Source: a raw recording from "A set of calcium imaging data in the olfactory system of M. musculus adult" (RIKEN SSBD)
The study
The authors use two-photon GCaMP imaging in living adult mice to compare activity during nasal airflow and during odors at several dilutions, in sensory neurons, their axon terminals in glomeruli, and mitral/tufted cells.

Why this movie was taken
It is one of many odor recordings, here valeraldehyde 1:100 (inferred from the file label) in a tracheotomized mouse with artificial sniffing, one cycle per 0.6 s (inferred). GCaMP3 (brighter when calcium rises) is in mitral/tufted cells, probably dendrites in glomeruli (inferred). Both panels show the same 390 x 24 µm strip, 0.66 µm per pixel. Top: fluorescence in gray. Bottom: dF/F against the mean of 48-53 s, 4 µm blur: black no change, red to yellow to white increases, blue to cyan decreases; detector offset not subtracted. The 284 frames, 0.098 s apart, each average 3 scans and cover 48.0-75.9 s of an 81 s recording. Odor lasts 12 s; onset is not recorded but inferred at about 55 s. Sniff times are unknown. No motion or bleaching correction.

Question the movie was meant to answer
Does calcium in mitral/tufted cells change around the odor exposure, and if so where, when and in which direction?

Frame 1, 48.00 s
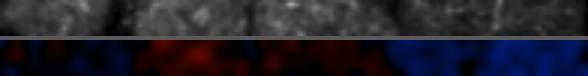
The mouse olfactory bulb is shown here in its resting state, about 7 s before the inferred onset of valeraldehyde. GCaMP3 in mitral/tufted cells reveals at least four textured domains separated by dark gaps. At roughly 70-120 µm across they fit glomeruli, and the mottling is probably packed dendritic tufts; a thin bright process crossing the last, dimmer domain may be a dendrite.

In each glomerulus, axons of sensory neurons sharing one odorant receptor release glutamate onto mitral/tufted dendrites. Depolarization and spikes there admit calcium, while periglomerular and other interneurons inhibit the same cells, so an odor can raise calcium in one glomerulus and lower it in its neighbour. Airflow alone can also drive sensory neurons, so artificial sniffing may supply rhythmic input before any odor. The experiment asks what valeraldehyde adds to or subtracts from that ongoing activity.

At present, calcium appears slightly above the pre-odor mean in the second and third domains, slightly below it in the last, and mixed in the first. Because the differences largely follow domain borders, they may be glomerulus-wide fluctuations, perhaps from sniff phase or spontaneous firing. However, one frame cannot separate these from slow drift, and this frame belongs to its own baseline.

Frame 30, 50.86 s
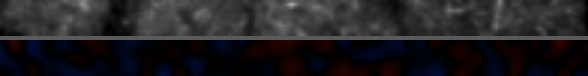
The glomeruli are already active before odor: calcium in the mitral/tufted dendrites of the third and last domains pulses every 0.6 s, in opposite phase and without a lasting trend. The last domain peaks near 48.3, 48.9, 49.5, 50.1 and 50.7 s, swinging about 6% to either side of its mean. The third swings by about 5% and is high when the last is low. The first follows the last weakly, and the second shows no clear rhythm, only a slide from a slightly raised start. This repeated reversal argues against the slow drift suggested earlier as an explanation.

A period equal to the inferred sniff cycle points to airflow-driven input rather than free-running spontaneous firing. In other work, airflow or artificial sniffing alone activates sensory axons in about half of the glomeruli, to different degrees [PMC13116878]. Opposite timing could reflect different receptor input or inhibition during part of each sniff; dF/F alone cannot tell. The dendritic texture holds its place, and nearly every part of each domain changes in the same direction, so movement or focus shift is unlikely to be the main cause.

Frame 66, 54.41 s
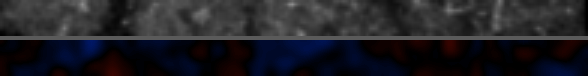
Before the inferred odor onset, the mitral/tufted dendrites still show only small calcium fluctuations, with no sustained response in any glomerulus. The third and last domains keep pulsing in opposite phase every 0.6 s, each by about 5% either side of its mean, so the rhythm has now run unbroken for ten sniffs. The first pulses weakly in step with the last. The second does not pulse; its calcium sags slowly, to about 6% below baseline at 52.2 s, and returns near baseline by 54.41 s.

This regularity strengthens the case for airflow as the pacemaker. Repeat trials of the same odor show the same opposed pulses at nearly the same times in the recording, which a free-running spontaneous oscillation would not produce, and which breathing through the tracheal tube is unlikely to produce. Neighbouring glomeruli thus hold fairly fixed airflow phases, probably through different receptor input shaped by local inhibition. The second's slow sag may be spontaneous firing or drift. Patches smaller than a glomerulus may be largely photon noise. Valeraldehyde must produce a larger or longer-lasting change than these fluctuations to count as a response.

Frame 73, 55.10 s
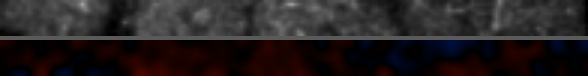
The glomeruli reach the inferred valeraldehyde onset without a clear odor response: mitral/tufted signal still moves by small amounts in both directions. Calcium in the third domain is slightly raised at 54.5-54.6 s, falls to about 8% below baseline by 54.90 s and is slightly raised again by 55.10 s. The last domain does the reverse, lowest at 54.61 s and highest at 54.90 s, then near zero. The contrast at 54.90 s stops at the domain borders, which favours glomerulus-wide activity over random noise.

This is one more turn of the opposed 0.6 s cycle, so airflow remains its likeliest cause. Each fall is spread over about 0.3 s, a pace compatible with GCaMP3 decay, measured at 0.22-0.25 s in heart cells [PMC4630588], so the fluctuation needs no help from focus shifts. The slight rise in the second and third domains at 55.10 s stays within pre-odor fluctuations. Odor may not yet have reached the epithelium, or the onset estimate may be off.

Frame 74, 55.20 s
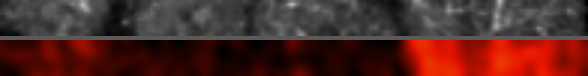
Mitral/tufted dendrites in the last glomerulus now fire together, and calcium rises across the whole domain within one 0.1 s frame. At 55.10 s this domain was near baseline. Now its dF/F averages about 28%, far above every earlier fluctuation, its fluorescence is visibly brighter, and fine processes stand out from the dim background. The first glomerulus starts in the same frame: its rise, about 11%, is weaker but already well outside its pre-odor range of about 4%. The timing fits valeraldehyde's inferred arrival: sensory axons probably release glutamate onto these tufts, and the resulting depolarization and spikes admit calcium. Such a synchronous onset is plausible because, as known from other work, sister mitral/tufted cells share input and are coupled by gap junctions and glutamate spillover.

The rise of the last glomerulus stops at the border with the third, which stays near baseline like the second. With the texture in place, this argues against a focus shift and for glomerulus-specific drive. A spontaneous or airflow-driven burst remains possible until the rise proves lasting.

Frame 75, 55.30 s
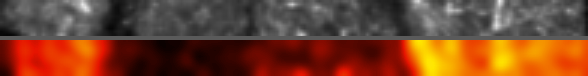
The mitral/tufted dendrites of the first glomerulus now respond as strongly as the last did one frame earlier. Calcium there rises across the domain to about 37% and stops at the dark gap beside the second domain, so its start at 55.20 s was real. The last glomerulus keeps climbing, to about 58%, so its rise is not a one-frame flash. Its gain is largest near its inner border and along the bright process, perhaps where active dendrites are densest, although the unsubtracted offset mutes dF/F in dim areas.

The third domain rises to about 15%, three times its pre-odor swing, so it has probably begun to respond about 0.1 s after the other two. The second stays near baseline between two active neighbours. This favours receptor-specific drive over a shared brightness change. The first appears to trail the last, but both began in the same frame and a smaller response would also emerge later through GCaMP3. The third's later start may reflect weaker receptor binding or slower recruitment. Whether the rise outlasts one sniff is still open.

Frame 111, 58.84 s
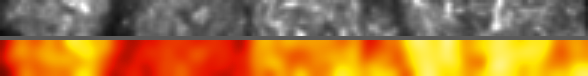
Valeraldehyde now drives mitral/tufted dendrites in all four glomeruli, and three of them pulse with every sniff. After an initial rise, calcium in the first and last dips at 55.7-55.8 s and then peaks every 0.6 s, swinging about 15% to either side of a raised mean. The third climbs without a dip to about 94% at 55.89 s, lighting its dendritic texture, then falls to a lower, pulsing plateau by about 57 s. Its pulses now nearly coincide with those of the last, although airflow alone drove them in opposite phase. Odor has therefore retimed its input within the sniff, so each inhalation probably brings a fresh odor-evoked release of glutamate.

The second glomerulus is different: raised only about 20% at 55.8-56.0 s, it climbs to 47% by 56.38 s, wavers between about 35 and 55%, and scarcely follows the sniffs. Its own tufts brighten, so scattered light from neighbours cannot explain the whole rise. Averaged over each sniff, the first and last stay raised for more than 3 s and decline little, while the third loses about a quarter.

The glomeruli thus differ in delay, size and persistence as well as in sniff timing. Late recruitment may reflect weaker receptor binding or early inhibition. The third's decline probably involves receptor adaptation, periglomerular inhibition or reduced glutamate release. No glomerulus falls below baseline at these moments.

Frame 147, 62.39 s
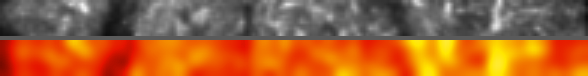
The mitral/tufted response to valeraldehyde is now fading slowly and unevenly, although the odor should still be present. Calcium in the first, third and last glomeruli still pulses with every sniff, by more than 10% to either side of the mean, so decline has to be judged over whole cycles. Averaged that way, the last slides from about 93 to 76% and the first from about 65 to 56%. The third holds near 60% until about 61.5 s, then sags slightly. The second recovers from its low at 58.84 s, wavers, and by 62.39 s lies near 48%, still without clear pulses; its earlier slip was a passing dip.

Uniform bleaching or one shared fall in odor supply would not explain this mixture. In other work, the habituation of glomerular responses after long odor exposure was traced mainly to the sensory neurons rather than the bulb [PMC4585128], so receptor adaptation is a likely contributor, weighted differently in each glomerulus; presynaptic and periglomerular inhibition may add to it.

Within the last domain, the bright process and inner border stay most active while the outer part stays weaker, perhaps because different dendrites, or even a separate glomerulus, lie there. All four remain above baseline.

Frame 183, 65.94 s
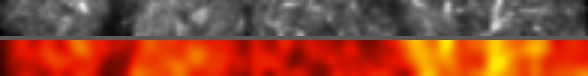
Valeraldehyde's hold on the third glomerulus is now weakening most: averaged over each sniff, calcium in its mitral/tufted dendrites stays near 50% until about 64 s and then falls to about 35% by 65.9 s. Its pulses continue, and at the trough at 65.94 s some patches come close to baseline. The sniff-averaged decline takes seconds, longer than GCaMP3 decay, so the drive itself is probably waning. It also precedes the expected odor end near 67 s, which points to receptor adaptation or to presynaptic or periglomerular inhibition rather than odor removal.

The first and last glomeruli pulse just as regularly and fade more gently, each losing about one seventh over the interval, so the last's earlier decline has slowed. Its inner border and bright process remain the most active parts. The second glomerulus, recruited late, wavers between about 33 and 55% with no lasting trend. The low patches in the third domain recur in the same places, favouring less active or unlabelled neuropil there over photon noise alone.

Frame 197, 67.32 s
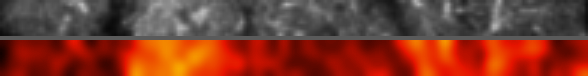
Mitral/tufted dendrites in three glomeruli keep the sniff rhythm that has ridden on their odor response from the start, then lose calcium together around the inferred valeraldehyde end. The first, third and last domains peak at 66.1-66.2 s and again at 66.7-66.8 s and weaken between, as each inhalation probably renews sensory glutamate release. The third leads and the last trails by about 0.1 s, a lag kept through the odor, suggesting later or longer drive in the last.

The pulse at 66.8 s is the twentieth since onset in the first and last glomeruli. Twenty sniffs of 0.6 s make 12 s, the length of the exposure. The next upstroke, due near 67.2 s, does not come: by 67.32 s calcium has dropped to about 17% in the first, 18% in the third and 31% in the last, below or, in the third, just below the preceding troughs, as if a sniff arrived without odor.

The second barely pulses and stays raised near 45%, perhaps through persistent firing or slow input. Its steadiness argues against a shared brightness change.

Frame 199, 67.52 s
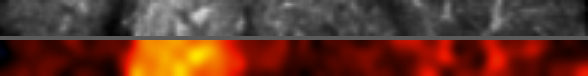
Mitral/tufted dendrites now split into two behaviours: calcium in the second glomerulus climbs while the other three keep losing it. The second was steady to 67.42 s, then brightens across its domain by 67.52 s, most strongly at its brightest tufts, with sharp borders at the flanking gaps. The first and third settle close to baseline. Counting from the peaks at 66.14 and 66.83 s, another pulse was due around now, and its absence so far supports the odor having cleared, though sniff timing is uncertain.

The second's rise is therefore probably not ordinary sniff-by-sniff excitation. Release from lateral or periglomerular inhibition as its neighbours fall quiet, or an odor-off response, could produce it. A late odor-driven pulse remains possible, while a brightness change common to all domains does not fit.

In the last domain, neuropil between the processes drops towards baseline, while the bright process stays active, perhaps through slower calcium clearance in thicker dendrites.

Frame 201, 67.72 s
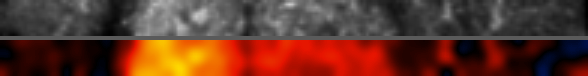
Mitral/tufted dendrites in the third glomerulus now reactivate as those in the first and last fall quiet. Calcium in the third starts up weakly at 67.62 s and is clearly raised across the domain, to about 27%, by 67.72 s, ending at its borders, so its near-baseline state at 67.52 s was a trough rather than the end of its activity. The second glomerulus, which rose first, holds its high level.

The timing is telling. The third's last odor pulse peaked at 66.7 s, so another odor pulse belonged near 67.3 s; the present one falls instead at the moment of the sniff at which plain airflow drove this glomerulus before odor. The third thus seems to have returned to its airflow timing, which supports odor clearance and makes a delayed breath of residual odor less likely. An odor-off response or release from inhibition may still add to its size, which exceeds the pre-odor pulses.

In the last domain, the bright process loses more calcium but stays above baseline, while outer neuropil dips slightly below. This could be its own airflow trough, since it was low before odor whenever the third was high, though noise could produce such small dips.

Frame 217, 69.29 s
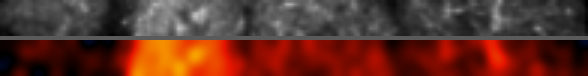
Mitral/tufted dendrites in the second glomerulus keep firing after the inferred odor end, while the third and last return to opposed pulses. The second stays strongly raised, reaching about 59% at 68.31 s, for about 1.8 s after its climb at 67.52 s, longer than GCaMP3 decay alone should allow. Persistent odor-off excitation or lasting release from inhibition probably sustains it; odor-off responses are known but uncommon among cells and regions around glomeruli [PMC3578271].

Calcium in the third peaks at 68.41 and 69.00 s, when neuropil in the last is at or slightly below baseline; near 68.70 and 69.29 s they reverse. The spacing is one sniff and the phases match those before odor, so airflow again paces both. The third is nevertheless changed: its pulses are about twice their pre-odor size and even its troughs stay above baseline, so raised excitability or release from inhibition probably adds to plain airflow input.

The last's dip at 68.41 s is no deeper than its pre-odor troughs and reverses within one sniff, which argues against post-odor suppression. Fine processes reappear there with each rise, as active dendrites would. The first stays close to baseline.

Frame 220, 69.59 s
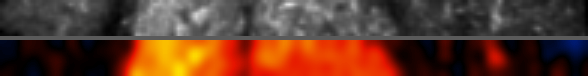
Mitral/tufted dendrites in the third glomerulus now fire together again, about 2.5 s after the inferred odor end. Calcium there edges up at 69.39 s, jumps across the whole domain by 69.49 s and gains a little more by 69.59 s, reaching about 39% and stopping at both borders. Its tufts brighten in place, so a burst of glutamate-driven spiking is more likely than lateral movement. The rise comes one sniff after its high at 69.00 s, at its airflow phase, so airflow probably times it. It far exceeds the small pre-odor pulses, however, so lingering excitability or release from inhibition may be amplifying ordinary airflow input. Residual odor fits less well, because odor drove this glomerulus at a different moment of the sniff.

The second glomerulus climbs slightly in step, while the last falls over the same 0.3 s. Its outer neuropil drops below baseline, though the bright process stays raised. Opposed timing thus continues, perhaps through lateral inhibition or different input phases. The first stays near baseline.

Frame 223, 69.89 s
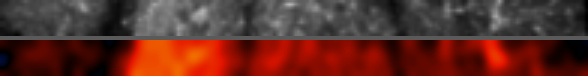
Activity passes again from the third glomerulus to the last, as the third's burst ends and mitral/tufted dendrites in the last regain calcium. The third loses a little by 69.69 s and more over the next 0.2 s, yet stays above baseline. The last remains low at 69.69 s, then rises across most of its neuropil, led by the bright process, which regains its raised level by 69.89 s. That is about 0.6 s after its previous high at 69.29 s, so airflow input probably paces both glomeruli at different phases, with lateral inhibition perhaps sharpening the alternation.

The second glomerulus also declines with the third, though far less, and remains the most active. Its sustained post-odor excitation therefore seems to carry a small pulse. The first is only faintly raised, within its usual fluctuations. A ventilation-linked focus shift could still contribute, since fine processes in the last sharpen as its signal rises.

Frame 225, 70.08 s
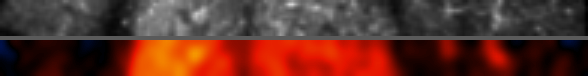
Mitral/tufted dendrites in the third glomerulus fire another synchronized burst, about 3 s after the inferred odor end. Calcium there barely changes by 69.98 s, then jumps across the whole domain by 70.08 s, with the tufts brightening in place and the rise ending at the borders. The previous jump came at 69.49 s, so the 0.6 s interval matches one sniff and strengthens the case for airflow-timed glutamate release. The burst's size still suggests raised excitability.

The second glomerulus climbs slightly in the same phase, most at its brightest tufts, so a small sniff-linked pulse again rides on its sustained activity.

The last glomerulus moves oppositely: its neuropil falls towards baseline while two bright processes stay raised. The fall and the third's rise begin within about one frame of each other, so the order cannot show whether the third inhibits the last or the two simply receive input at different phases of the sniff. The fall, about 7% over 0.2 s, is a pace GCaMP3 decay allows. The first sinks to around baseline.

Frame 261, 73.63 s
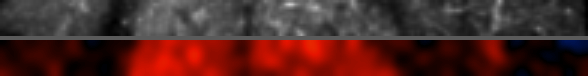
The post-odor excitation of the second glomerulus is now running down, while the third keeps pulsing with little loss. Averaged over each sniff, calcium in the second's mitral/tufted dendrites falls from about 44% near 70.5 s to about 26% by 73.5 s, still with a small pulse in step with the third. A fall over seconds outlasts GCaMP3 decay, so the drive itself is probably waning as persistent firing or release from inhibition subsides.

The third peaks every 0.6 s, at first near 39% and later at 30-34%, and its sniff average slips only from about 28 to 23%. Airflow therefore still drives it more strongly than before odor, more than 6 s after the inferred odor end. The different decay suggests that separate processes sustain the two glomeruli.

In the last glomerulus, calcium pulses by about 6% to either side of baseline in opposite phase to the third, with the bright process usually its most active part. Its neuropil dips slightly below baseline with each trough and returns within the sniff, which again argues against lasting suppression there. The first fluctuates near baseline, so bleaching common to all domains cannot explain the second's decline.

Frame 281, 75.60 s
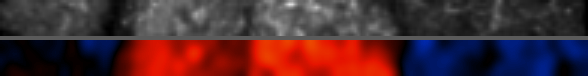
The mitral/tufted dendrites of the third glomerulus still pulse strongly more than 8 s after the inferred odor end. Calcium there peaks near 73.8, 74.4, 75.0 and 75.6 s, each time at about 30%, and falls to about 13-17% between, a spacing that fits sniff-timed glutamate release. The peaks do not shrink, so its excitability has not visibly waned in this interval.

The second stays raised at about 25%, roughly half its level just after odor. It pulses partly in step with the third but is still high at 75.31 s, when the third is low, so persistent excitation as well as airflow sustains it.

Calcium in the last glomerulus falls as the third rises, and its dips spread until nearly the whole domain, including the bright process, is at or below baseline at 75.01 and 75.60 s. Rebounds to around baseline between dips argue against steady suppression; phase-dependent inhibition or withdrawal of airflow drive is likelier. The rebounds also grow smaller, so a slow sag of a few percent, from weak suppression or bleaching, may deepen the dips. The first dips weakly in the same phase.

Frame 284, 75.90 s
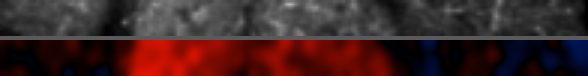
Mitral/tufted dendrites in the third glomerulus come off their latest pulse as those in the last recover, so the alternation continues nearly 9 s after the inferred odor end. Calcium in the third slips by 75.70 s and falls across the domain over the next 0.2 s, to about 13%, yet stays above baseline. That pace is compatible with GCaMP3 decay once a sniff's glutamate input stops.

The last stays low until 75.70 s, then returns to around baseline, led by the bright process, while its outer end remains low. This quick rebound makes bleaching an unlikely main cause of the broad dip at 75.60 s and favours a passing phase of inhibition or reduced airflow drive. The first stays at baseline.

The second barely changes, so its excitation outlasts individual sniffs. Valeraldehyde thus raised calcium in all four glomeruli, but as the movie closes, about 5 s before the recording itself ends, only the second and third remain clearly elevated. The third does so with pulses still at their pre-odor airflow timing, so amplified airflow input is likelier there than residual odor; what sustains the second is unresolved.

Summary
In each olfactory bulb glomerulus, sensory axons carrying one receptor type excite mitral/tufted dendrites, while local interneurons restrain them; GCaMP3 reports the resulting calcium. Before odor (48.0-55.1 s) two of four probable glomeruli, the third and last, pulsed every 0.6 s in opposite phase by about 5%, the first weakly with the last, the second not at all. At 55.20 s, close to valeraldehyde's inferred arrival, calcium rose in the last and first, followed by the third at 55.30 s; the second climbed slowly to about 47% by 56.4 s. Throughout the odor the first, third and last pulsed with every sniff, now nearly in phase, on raised levels that faded unevenly, probably through receptor adaptation and inhibition. After twenty pulses, or 12 s, the next failed near 67.3 s. The first then returned to around baseline and the last to small airflow pulses around it. The second brightened at 67.52 s and then slowly declined, while the third resumed its pre-odor timing with about twice the pulse size on a raised level. The second and third were still elevated at 75.90 s.

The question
Yes for this trial, with inferred timing. Mitral/tufted calcium increases in all four glomeruli around the inferred odor onset: last and first from 55.20 s, third from 55.30 s with its peak at 55.89 s, second from about 55.6 s. The rises last for the whole exposure, respect glomerular borders and far exceed the fluctuations before 55.1 s; three carry a 0.6 s sniff rhythm of 10-17% either side of the mean. No glomerulus shows sustained suppression; the last dips below baseline only within sniffs, to about 9% at 75.60 s. At 75.90 s the second and third remain raised and the others lie near baseline. Three repeat trials show the same pattern, in one with onset about one sniff later. None is a blank, so the link to valeraldehyde still rests on timing. Response sizes cannot be compared between glomeruli because the detector offset was not subtracted, and slow decreases of a few percent could reflect bleaching.

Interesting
1. The second glomerulus responds late, scarcely follows the sniffs, brightens as its neighbours fall quiet (67.52 s) and stays raised for over 8 s while falling by about half. This could be an odor-off response, release from inhibition or lingering odor. I am confident of the persistence, which recurs in the repeats, but not of its cause. Imaging sensory terminals in the same glomerulus, with a photoionization detector tracking odor, would separate these.

2. The third glomerulus changes its timing within the sniff when odor arrives and changes back when it goes. After odor its pulses return to their airflow phase but are about twice as large. Odor may leave airflow responses amplified; residual odor fits less well, since odor drove it at another phase. I am confident of the rhythm and phase, moderately of amplification. Recorded sniff times, blank trials and stopped airflow would test it.

3. The third and last glomeruli alternate under airflow, before and after odor, yet pulse nearly together during it. Different mechanosensitive receptor input or inhibition locked to the sniff could explain this. I am confident of the alternation: it keeps its phase across repeats, follows glomerular borders and is uniform in sign within each, which a focus shift would hardly produce. The cause is open. Imaging sensory terminals, varied sniff rates and local GABA receptor block would help.

